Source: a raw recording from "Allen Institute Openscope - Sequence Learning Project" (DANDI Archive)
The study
Head-fixed mice on a running wheel passively watch three 2 s natural movie clips (A, B, C; greyscale footage of mice and their surroundings) while two-photon microscopy images four visual cortical areas at two depths each. It asks whether cortical neurons come to predict a learned sequence, and whether this is common to several areas.

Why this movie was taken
It is one of many raw recordings, not chosen for what it shows. Training session, fixed order A-B-C, repeats 123-133 of 500, 12 min in; no earlier training on record. Awake male mouse 684475, 102 days, Cux2-CreERT2;Camk2a-tTA;Ai93(TITL-GCaMP6f). Primary visual cortex, 175 µm deep. GCaMP6f in upper-layer excitatory neurons brightens when a cell fires. Left: fluorescence, fixed contrast. Right: same field as dF/F against each pixel's median in this clip, 0% black to +32% white; flickering speckle is noise. Pixels 1.21 µm (each panel about 390 µm wide). 142 frames, 0-59.26 s, about 0.42 s apart, each averaging 4 raw frames; motion-corrected, smoothed. Clips run back to back: A starts at 0.8 s and about every 6 s after, B 2 s and C 4 s after each A. Mean running speed is 0-1 cm/s, except 5 at 21-24 s and 2 at 24-27 s.

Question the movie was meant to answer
Which cells change in brightness, when, and is there any relation to the clips or running?

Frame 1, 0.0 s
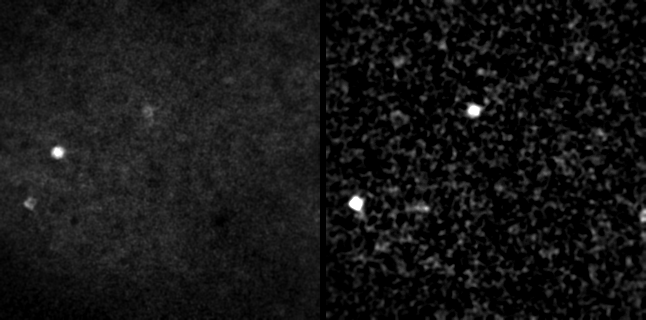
This is layer 2/3 of primary visual cortex in an awake mouse, where excitatory pyramidal neurons combine input relayed from the eye through layer 4 with local recurrent and feedback signals from other areas. Action potentials open voltage-gated calcium channels, and the calcium that enters binds GCaMP6f. The cell brightens within tens to hundreds of milliseconds and fades over roughly a second or less, so each 0.42 s frame sums recent firing. Firing in this layer is typically sparse, because each cell prefers particular image features. The experiment asks whether repeating A-B-C leads cells to respond to, or anticipate, particular clips.

By the timetable, clip C is about 1.2 s in and the mouse is nearly still. Most of the population is quiet: the neuropil is dim and only two somata stand well above their medians, one near the left edge and one nearer the middle. A faint ring, probably a soma with GCaMP excluded from its nucleus, and a short streak that may be a neurite are weaker candidates. The brightest cell shows no dF/F signal, so it is at its usual level; it may be overfilled with indicator or chronically high in calcium. One frame cannot tie the two active cells to clip C.

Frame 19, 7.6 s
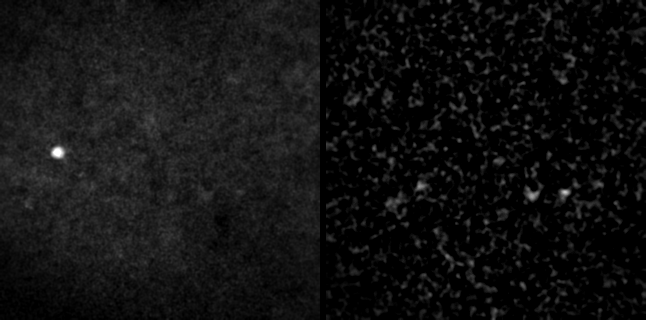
Small, changing groups of layer 2/3 cells fire while most stay near baseline, and several return at nearly the same point in the sequence. The soma near the left edge, active 1.2 s into clip C in the last note, falls back in A and stays quiet through B. It switches on again 1.1 s into the next C (5.9 s), peaks at 6.3 s and fades as A begins. The cell that showed as a faint streak, about 80 µm to its right, and a right-edge spot return with it, so both are real. A soma above and right of the constantly bright cell fires 1.6 s into the first C (0.4 s), weakly in B (3.8 s), and strongly again 1.5 s into the second C. Visual drive from mid-to-late C is likeliest; two passes cannot show prediction.

Not every cell repeats: the middle cell from the first C is silent in the second. A right-side soma fires only 0.7 s into C (5.5 s). Another soma near the middle and one at the left edge higher up begin together 1.8 s into B (4.6 s) and peak as C opens, so late B probably drove them. Now, 0.8 s into A, only weak spots remain. The brightest soma never changes, which fits indicator overfilling.

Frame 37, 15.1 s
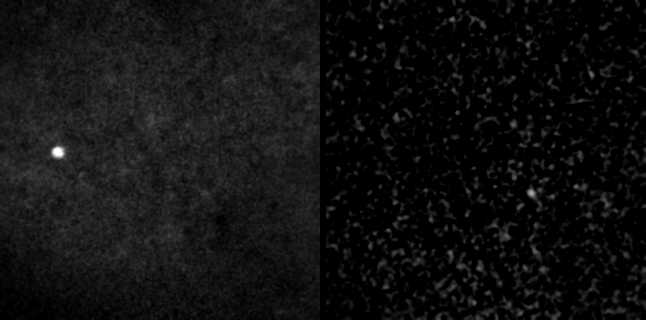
The left-edge cell keeps its link to clip C: it is dark 0.5 s into the third C (11.3 s), begins to brighten at 11.8 s, peaks beyond the dF/F scale 1.4 s into C (12.2 s) and is nearly gone by 12.6 s. Its partner about 80 µm away joins at the peak. A third pass at this phase strengthens the case for visual drive from mid-C. The fluorescence rise is about half that of the second C, as expected if spike number varies between repeats. The mouse is nearly still, so running is unlikely to explain it.

The pair seen at the previous B-to-C change also returns: the soma near the middle and the higher left-edge one light together 0.1 s into C (10.9 s), fitting late-B drive. A soma toward the right edge, active 0.3 s into A at 7.1 s, fires again 0.2 s into the next A (13.0 s).

Other cells hold their timing less well. The soma right of centre, active 0.8 s into A at 7.6 s, has no signal at 13.9 s but returns weakly now, 0.3 s into B. The field-wide rise in B (10.1 s) repeats one in the previous B (3.8 s), which favours synchronous neuropil activity, though a brightness or focus shift remains possible.

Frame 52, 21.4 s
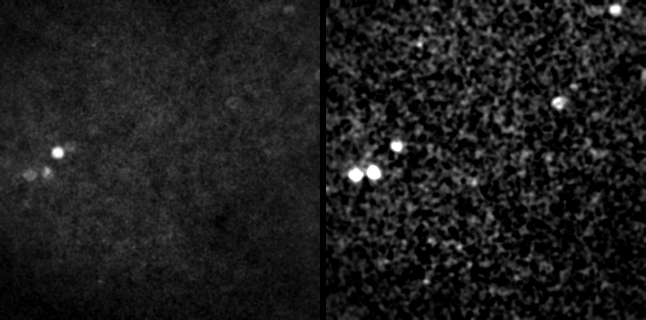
Layer 2/3 shifts from modest firing in C and A to many strongly active cells by 21.4 s, 0.6 s into B and within the period when the mouse runs. Three somata clustered around the constantly bright cell, a ring-shaped soma on the right and cells at the upper right and right edge stand out together, over a field-wide rise. Locomotion is known to raise V1 gain through cholinergic and noradrenergic input; the role of local disinhibition is disputed during visual stimulation (PMC5030095). One of the three also fired, more weakly, 0.7 s into the last B (15.6 s), so running may be amplifying a B response. Brain movement changing focus could add to the diffuse rise.

Clip-linked firing came before the logged run. The middle and left-edge pair lit together again at the B-to-C change (16.8 s), and the mid-C cells responded weakly 1.2 s into C (18.1 s). In A, a soma below and left of the constant cell fired until 19.3 s, then went silent as a neighbour about 14 µm away lit at 19.8 s. A soma toward the right edge was strong 0.5 s into A.

The first of those neighbours is one of the three active now, so it is not tied to A. It lies about 34 µm from the mid-C cell and says nothing against that cell's link to C.

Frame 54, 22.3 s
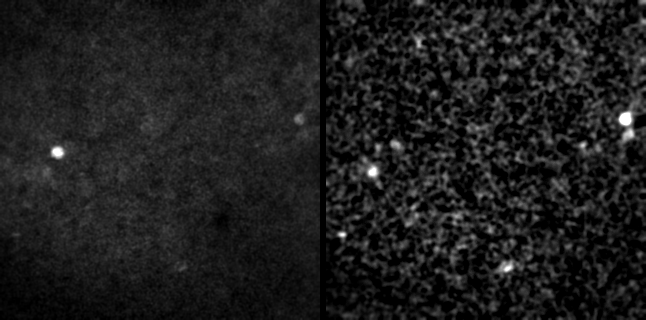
The active group turns over within a second while the mouse is still in its running period. All three somata around the constantly bright cell decline by 1.5 s into B, but out of step: the outermost fades first, while the one beside the bright cell strengthens at 21.9 s before falling. The ring-shaped soma and the upper-right cell both lose their signal within one frame, as expected if firing stops and GCaMP6f calcium signals decay; the upper-right spot at 21.9 s is another cell, about 30 µm away.

Meanwhile a soma near the right edge, silent at 21.9 s, becomes the strongest responder, probably through a short burst of spikes. A weaker neighbour and a cell in the lower field join it. Running alone, as a steady drive, would not predict this exchange; changing features in B, perhaps amplified by arousal, fit better, though spontaneous firing remains possible. The constant cell holds its position, arguing against sideways brain movement as the main cause, but not against a small focus shift. Later B repeats without running would help separate these influences.

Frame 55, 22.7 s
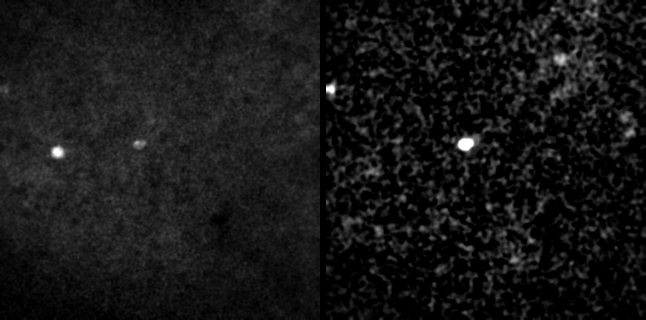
Firing passes to yet another small set of layer 2/3 cells at the very end of B, about 1.9 s in, with the mouse still in its running period. The soma near the middle, silent at 22.3 s, goes far beyond the top of the dF/F scale within one frame and becomes visible in raw fluorescence, so it probably fired a burst of several spikes. A left-edge soma switches on with it, and an upper-right cell rises weakly.

This is the fourth B-to-C change in a row at which the middle and left-edge somata fire together, after 4.6-5.0, 10.9 and 16.8 s, so coincidence is now an unlikely explanation. The middle cell's rise is at least twice that of the earlier, resting passes, as a locomotor gain increase would produce; the left-edge cell's is not larger.

The right-edge soma that led at 22.3 s falls almost to background, supporting a short burst followed by fast calcium clearance and GCaMP6f decay. Its neighbour and the lower-field cell also fade.

A late-B feature is the simplest drive. Firing just before C could in principle be anticipatory, because the fixed order makes the two coincide.

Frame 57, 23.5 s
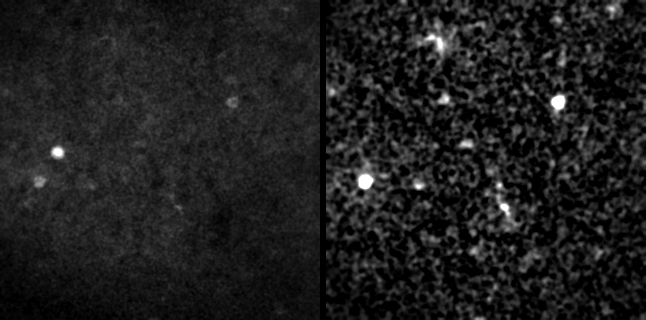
Activity passes to a new set of layer 2/3 cells across the B-to-C change, still during the run. A soma below the constantly bright cell and a ring-shaped soma on the right both begin to brighten 0.3 s into C (23.1 s) and are strong by 0.7 s, visible even in raw fluorescence. The right-side soma was also strong 0.7 s into C at 5.5 s and weakly active at 17.7 s, so the opening of C probably drives it, although it skipped one pass and fired in B at 21.4 s. The soma below the constant cell had not fired in C before, only in A at 19.8 s, so arousal or spontaneous firing may contribute there.

The middle soma stays above the scale at 23.1 s, then falls to a weak remnant, while the left-edge soma fades with it and the upper-right cell peaks and nearly disappears. The earlier groups are therefore decaying as the new one builds.

A branched patch near the top and a thin streak below the middle are now clear. Parts of the patch were faintly active at this phase at 5.5 and 17.7 s. Both are probably dendrites filling with calcium, from back-propagating or local dendritic spikes, although a small focus shift could contribute.

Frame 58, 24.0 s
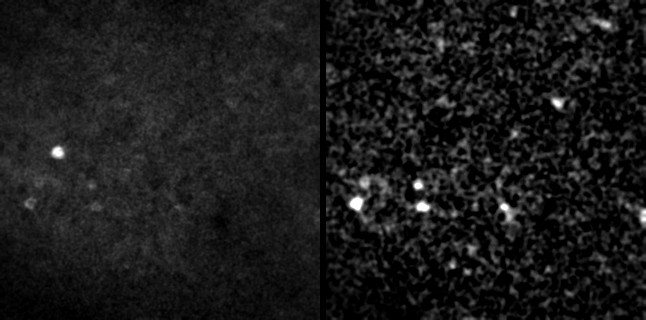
Layer 2/3 activity passes to neighbouring cells midway through C, 1.2 s in and as the faster running ends. The soma below the constantly bright cell falls from beyond the dF/F scale to a weak remnant within one frame, so its firing has probably stopped. Another soma about 30 µm away, silent at 23.5 s, lights up as a ring in raw fluorescence. Of two adjacent small cells to its right, the upper strengthens from a weak start and the lower switches on. The right ring-shaped soma fades but is not gone.

Opposite changes in close neighbours, with the constant cell fixed, argue against sideways movement or a uniform arousal effect. Different tuning to changing features in C is likelier: mouse V1 intermixes preferences, with only weak local clustering (PMC4974656).

The newly lit ring is the left-edge cell of earlier Cs. With the lower small cell it has now responded near mid-C in every pass so far, strongly at 6.3 and 12.2 s and weakly at 18.1 s, and the right-edge spot of 6.3 s joins again. That consistency makes visual drive from mid-C the best explanation. Its rise is smaller here than at 6.3 s, so running does not amplify every response.

The branched patch almost vanishes, as a brief dendritic event would, while the streak below the middle persists.

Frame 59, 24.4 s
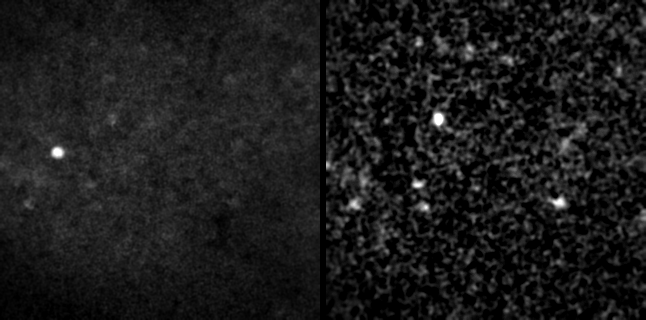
Layer 2/3 replaces its active cells again late in C, 1.6 s in. A soma above and right of the constantly bright cell, silent at 24.0 s, goes beyond the dF/F scale within one frame and appears faintly in raw fluorescence, so it probably fired a short burst. It did the same 1.5-1.6 s into C at 0.4 and 6.3 s and weakly at 18.5 s, though not at 12.2-12.6 s. A second soma, right of the middle in the lower half, also switches on.

The cells from mid-C decay together: the left-edge soma that lit as a ring drops to a weak remnant, the two small neighbours to its right fade unevenly, and the right ring-shaped soma and the streak below the middle lose their signal. Such rapid loss fits calcium clearance after firing stops.

Strong recruitment as average running slows suggests fast running is not required, and the same cell's responses at rest confirm this for it. A repeated late-C feature is the simplest drive; anticipation of A remains possible, because the fixed order does not separate the two.

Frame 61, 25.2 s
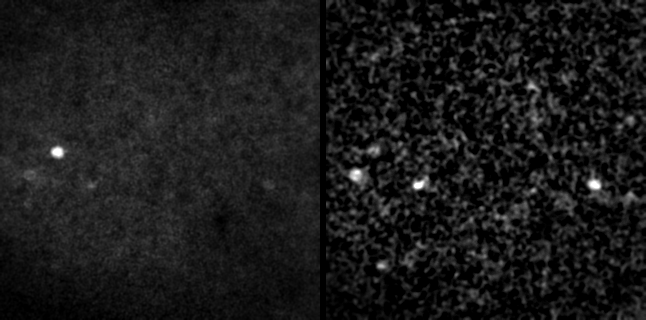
Layer 2/3 hands activity to another small set of cells across the C-to-A change. A soma below and left of the constantly bright cell and a cell in the lower left both switch on at 24.8 s. That frame straddles the boundary, so late C drive, anticipation of A and the first moments of A cannot be told apart. By 0.4 s into A the first is still bright, as a ring visible in raw fluorescence, so its firing probably continued, while the lower-left cell is already fading. The same soma fired 0.1-0.5 s into the previous A (18.9-19.3 s), which favours A's opening images, although it also fired in B at 21.4 s.

A soma toward the right edge, silent at 24.8 s, is now strong. It has responded 0.2-0.5 s into each of the last three As (7.1, 13.0 and 19.3 s), so the opening of A is its likely drive, with or without running. The upper of the two small neighbours from mid-C weakens, then brightens again, which needs new spikes rather than slow decay and shows it is not tied to C alone.

The soma that led late in C dims and then vanishes within two frames; its lower-field partner is gone in one.

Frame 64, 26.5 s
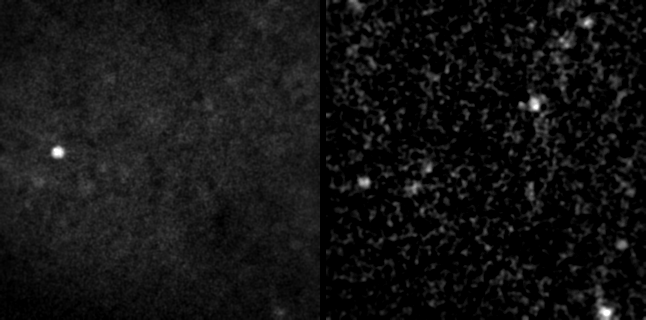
Layer 2/3 now hands its firing across A in two steps, first between immediate neighbours and then to cells elsewhere. By 0.8 s into A, a soma about 14 µm from the one that lit as a ring at A's opening switches on from silence. It strengthens beyond the dF/F scale at 26.1 s, when it is plainly visible in raw fluorescence, then falls to a weak remnant at 26.5 s, so it probably fired through mid-A and stopped. Its neighbour fades out as it peaks. The same two cells exchanged in the same order in the previous A (19.3 to 19.8 s), before the logged run, so changing images in A are the likelier cause and running is not required, though the second cell's rise is several times larger now. Offset timing fits different feature preferences better than shared arousal.

The right-side soma from A's opening is nearly lost within one frame, whereas the small neighbouring pair fades more slowly, perhaps sustained by a few further spikes.

By 1.7 s into A, a soma right of centre and another at the lower right edge switch on, with weaker upper-right cells. Late-A features are the simplest drive; anticipation of B is possible but untested. The background dims together, so a slight focus or neuropil change may contribute.

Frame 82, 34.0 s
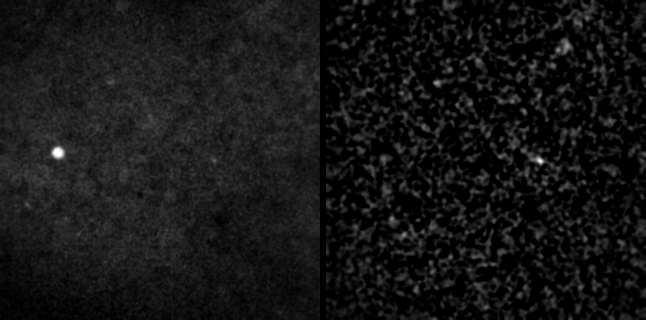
Layer 2/3 returns to sparse firing after the run ends, but the remaining responses keep their clip timing. By 0.9 s into B (27.7 s) one soma below and left of the constantly bright cell is strong. It belongs to the group of three active at 21.4 s, lies about 16-22 µm from the neighbours that exchanged in A, and also fired 0.7 s into B at 15.6 s; it returns 0.8 s into the next B (33.6 s). Early-to-mid B is therefore its likely drive.

The middle and left-edge pair skip the B-to-C change at 28.9 s. In the following C, the right-side soma fires 0.6 s in (29.4 s) and a mid-C cell at 29.8 s; the left-edge mid-C soma is barely above noise, so its link to C holds but with a very variable response. After two weak spots at A's opening (31.1 s), almost nothing fires in A.

Now, 1.2 s into B with the mouse nearly still, a compact spot right of centre stands out, as it did near this phase at 3.8, 10.1 and 16.0 s. B during running recruited several stronger cells, which supports a running-linked gain increase. The field-wide low at 32.4-32.8 s begins in late A; it could be quieter neuropil or a slight focus change.

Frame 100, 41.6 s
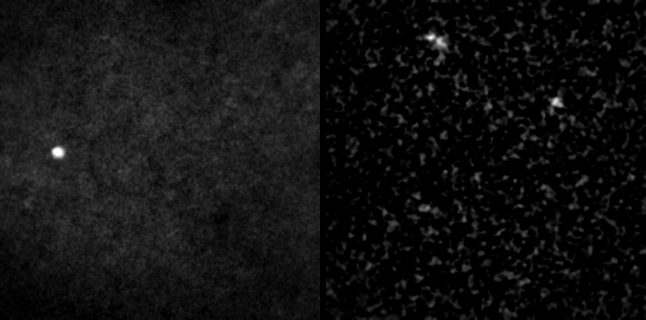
Layer 2/3 still produces strong, brief responses while the mouse is nearly still, so running is not required for them, although fewer cells respond per frame than during the run. A soma right of centre stands out 1.8 s into C (36.6 s). It is silent 1.0 s into A, when a soma below and right of the constantly bright cell exceeds the dF/F scale, probably after a burst, with a fainter neighbour. Neither had responded strongly at these phases before, so spontaneous firing is possible.

No cell stands out 0.3 s into B (39.1 s), amid a field-wide low that began in late A (38.7 s), like that at 32.4-32.8 s; B's opening therefore cannot have started it. Two other cells appear 1.5 s into B, then fade.

At the very end of B (40.8 s) the middle and left-edge pair fire strongly together, after skipping one B-to-C change and barely responding at the next. Now, 0.8 s into C, the right-side soma seen at 5.5, 23.5 and 29.4 s brightens again; it was weak 0.5 s into the previous C. A two-lobed patch near the top returns at the place and phase of the branched patch at 23.5 s. Early-C drive is now the likeliest explanation for both.

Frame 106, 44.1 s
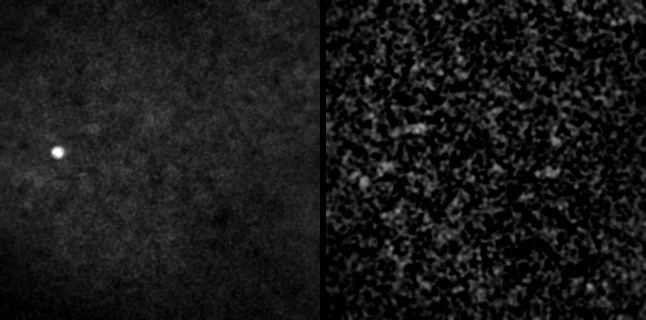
Layer 2/3 stays sparse through mid-to-late C and into A, with brief responses that repeat earlier clip timings. The top patch fades and the upper-right soma is gone by 1.2 s into C, when a soma below and right of the constantly bright cell, faint at 41.6 s, becomes strong and the left-edge soma lights weakly. Both vanish within one frame. These are the two mid-C cells of earlier passes: the first has responded near this phase in every C so far, and the left-edge one in every C too, but with a size that ranges from very strong at 6.3 s to barely above noise at 29.8 and 35.7 s. Stable timing with variable gain is also reported for V1 responses to repeated natural movies, there across weeks (PMC8397750).

A soma toward the right edge is active 0.5 s into A (43.3 s), the phase of its responses at 13.0, 19.3 and 25.2 s. Early-A drive is well supported, and running is not required.

The field-wide low returns late in C (42.4 s), so it is not specific to late A. By 1.3 s into A the whole field brightens with no dominant soma. This could be synchronous neuropil input or a slight focus change.

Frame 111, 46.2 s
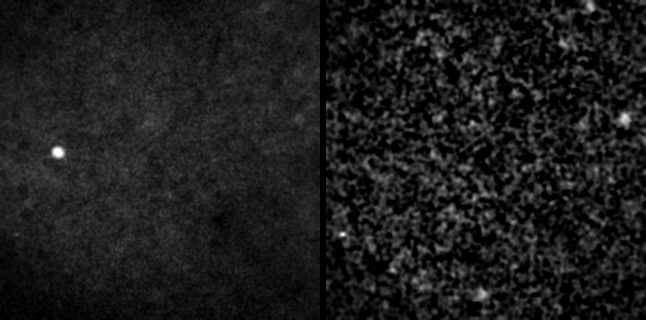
Layer 2/3 goes from a near-silent A-to-B change to two successive small groups in mid-B, with the mouse nearly still. The soma below and left of the constantly bright cell starts weakly 0.6 s into B, is strong at 1.0 s (45.8 s) and gone by 1.4 s, so it probably fired a short burst. It fired at nearly this phase at 15.6, 21.4, 27.7 and 33.6 s, so early-to-mid B probably drives it. The compact spot right of centre, active in mid-B at 3.8, 10.1, 16.0 and 34.0 s, shares its brief peak.

By 1.4 s into B, a right-edge soma switches on and a faint lower-field cell strengthens, while an upper-right cell, also active near mid-B at 16.0 and 39.9 s, persists. The right-edge soma is the one that led 1.5 s into B during the run (22.3 s), so running is not required for it, though its response is weaker now and absent from the intervening B repeats. The lower-field cell is about 45 µm from the one active then, so that pairing does not recur.

The field brightens by about 3% in mid-B from a small dip that begins in late A, as in earlier passes; clip-locked neuropil input would explain this, though a focus shift remains possible.

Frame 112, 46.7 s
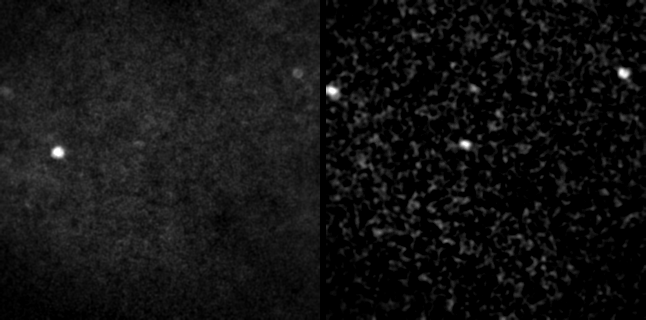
Layer 2/3 hands its firing from the mid-B cells to three widely separated ones at the very end of B, about 1.9 s in, with the mouse nearly still. A left-edge soma, one near the middle and one at the upper right all rise from background within one frame and show in raw fluorescence, so each probably fired a short burst. The right-edge soma and lower-field cell fade together; the upper-right soma lies about 55 µm from that right-edge soma, so it is a different cell.

The middle and left-edge somata are the pair that fired together at the B-to-C changes around 5, 10.9, 16.8, 22.7 and 40.8 s. The upper-right soma joined them at 10.9 s and weakly at 40.8 s, but not at 22.7 s, when the upper-right cell was another one about 77 µm away. A late-B feature is the likeliest shared drive, and running is not required. Anticipation of C remains possible, since the fixed order makes the two coincide, and the frame may include C's first moments.

The background dims while these cells brighten, so a uniform brightness change cannot explain them.

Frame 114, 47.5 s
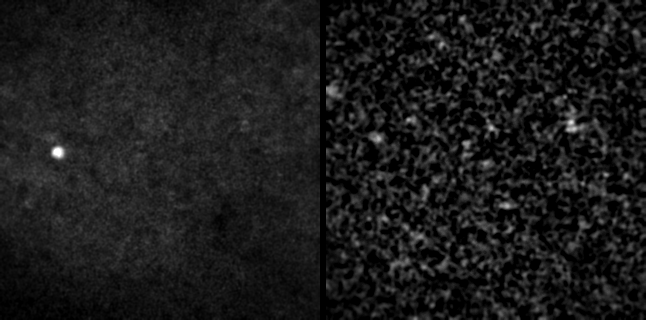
Layer 2/3 lets the late-B trio fall silent as C opens, and recruits only weak activity in its place, with the mouse nearly still. The three cells end out of step. By 0.3 s into C (47.1 s), the middle and upper-right somata have already dimmed, while the left-edge soma stays strong. It probably fired slightly longer, perhaps into C's opening, before dropping to less than half by 0.7 s. In the run the left-edge cell was likewise brightest at 23.1 s, one frame after the middle cell's peak, and it outlasted the middle cell again at 41.2 s, so the pair's small offset looks repeatable.

A right-side soma, faint in raw fluorescence, now appears, but it lies about 29 µm from the ring-shaped soma that responds early in C, which is barely above noise in this pass. That early-C response is therefore unreliable. A weak streak below the middle lies where one was strong at this phase at 23.5 s; its smaller signal, close to noise, would fit lower gain at rest.

The field-wide rise could be neuropil input or a focus shift.

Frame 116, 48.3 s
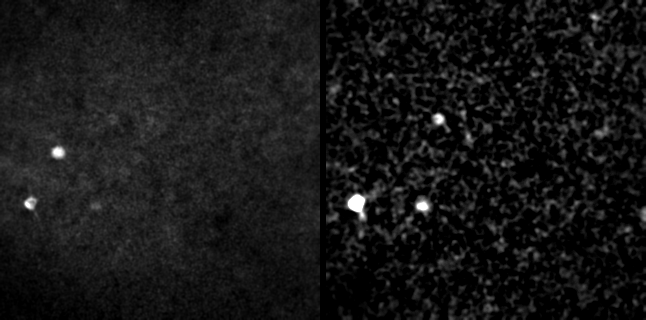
Layer 2/3 moves from weak activity early in C to strong, staggered firing in mid-to-late C, with the mouse nearly still. By 1.1 s into C (47.9 s), the left-edge soma below the constantly bright cell exceeds the dF/F scale, joined by the soma about 80 µm to its right and a right-edge spot. The left-edge ring brightens further in raw fluorescence by 1.5 s, to its largest response so far, so its firing probably continues. Its attached process, probably a proximal dendrite, dims meanwhile, perhaps because thin dendrites clear calcium faster.

These are the mid-C cells of 6.3, 12.2 and 24.0 s. The soma above and right of the constant cell now follows at 1.5 s, as it did late in C at 0.4, 6.3 and 24.4 s. The same cells in the same order make mid-to-late-C drive well supported, with strength that varies between repeats. The left-edge cell responds more here, and at 6.3 s, than it did as the run ended, so running is not what sets its size.

This soma was dark at 47.5 s, so it is separate from the higher left-edge cell that fires late in B.

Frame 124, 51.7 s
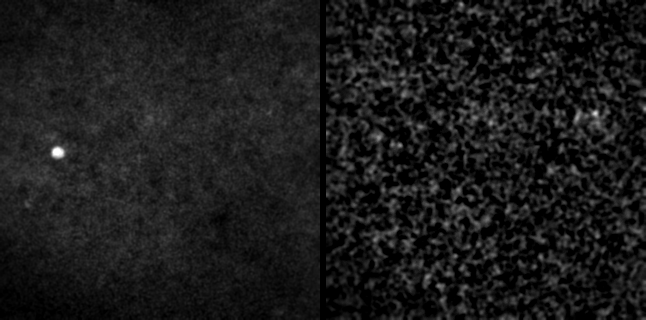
Layer 2/3 falls from its mid-to-late-C burst to near silence in A after one brief early response, with the mouse nearly still. As C gives way to A (48.8 s), the upper soma and the one to the right of the left-edge cell have already lost their signal. The left-edge soma fades strongly in raw fluorescence but still exceeds the dF/F scale, and is nearly gone 0.8 s into A. This fits a larger calcium load decaying after firing stops, so it need not mean the cell responds to A. The soma toward the right edge that responds early in A fires strongly 0.3 s in (49.2 s), as at 25.2 and 43.3 s, and is gone a frame later.

No cell stands out from 0.8 to 1.6 s into A, where one soma fired strongly during the run (26.1 s). That fits lower gain at rest or an unreliable response.

Now, 0.9 s into B, weak paired spots at the upper right emerge amid a field-wide rise, which could be neuropil input or a focus shift; the right-hand spot was also active 0.8-0.9 s into B at 27.7 and 33.6 s. The soma below and left of the constant cell, strong near this phase in several earlier Bs, is absent, so its B response skips repeats.

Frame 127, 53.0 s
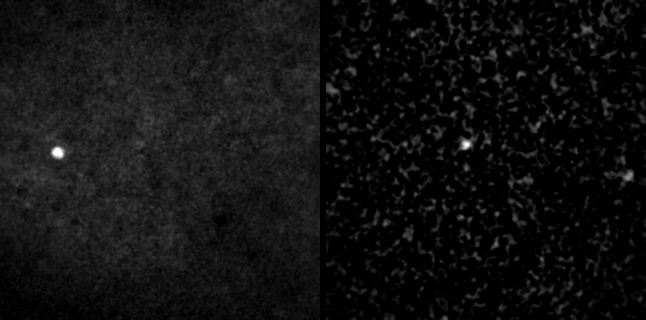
Layer 2/3 passes brief activity between single cells from mid-B into C's opening, with the mouse nearly still. The weak upper-right pair is lost by 1.3 s into B (52.1 s), when the compact spot right of centre responds strongly and shows faintly in raw fluorescence. It falls to near noise within one frame, as expected after a short burst. It was active near this phase at 3.8, 10.1, 16.0, 34.0 and 45.8 s, and the upper-right cell beside the field's top edge, active in mid-B at 16.0 and 45.8 s, lights with it, so mid-B drive is well supported for both.

The soma near the middle starts weakly 1.7 s into B (52.5 s) and strengthens by 0.2 s into C, alongside a right-edge cell that persists. It is the middle cell of earlier B-to-C changes. Its start favours late-B drive over C's opening, though anticipation remains possible. Its left-edge partner barely exceeds noise and the upper-right cell is silent, so the cells that often fire together can also respond separately. The background dims meanwhile, so a field-wide brightening cannot explain the rise.

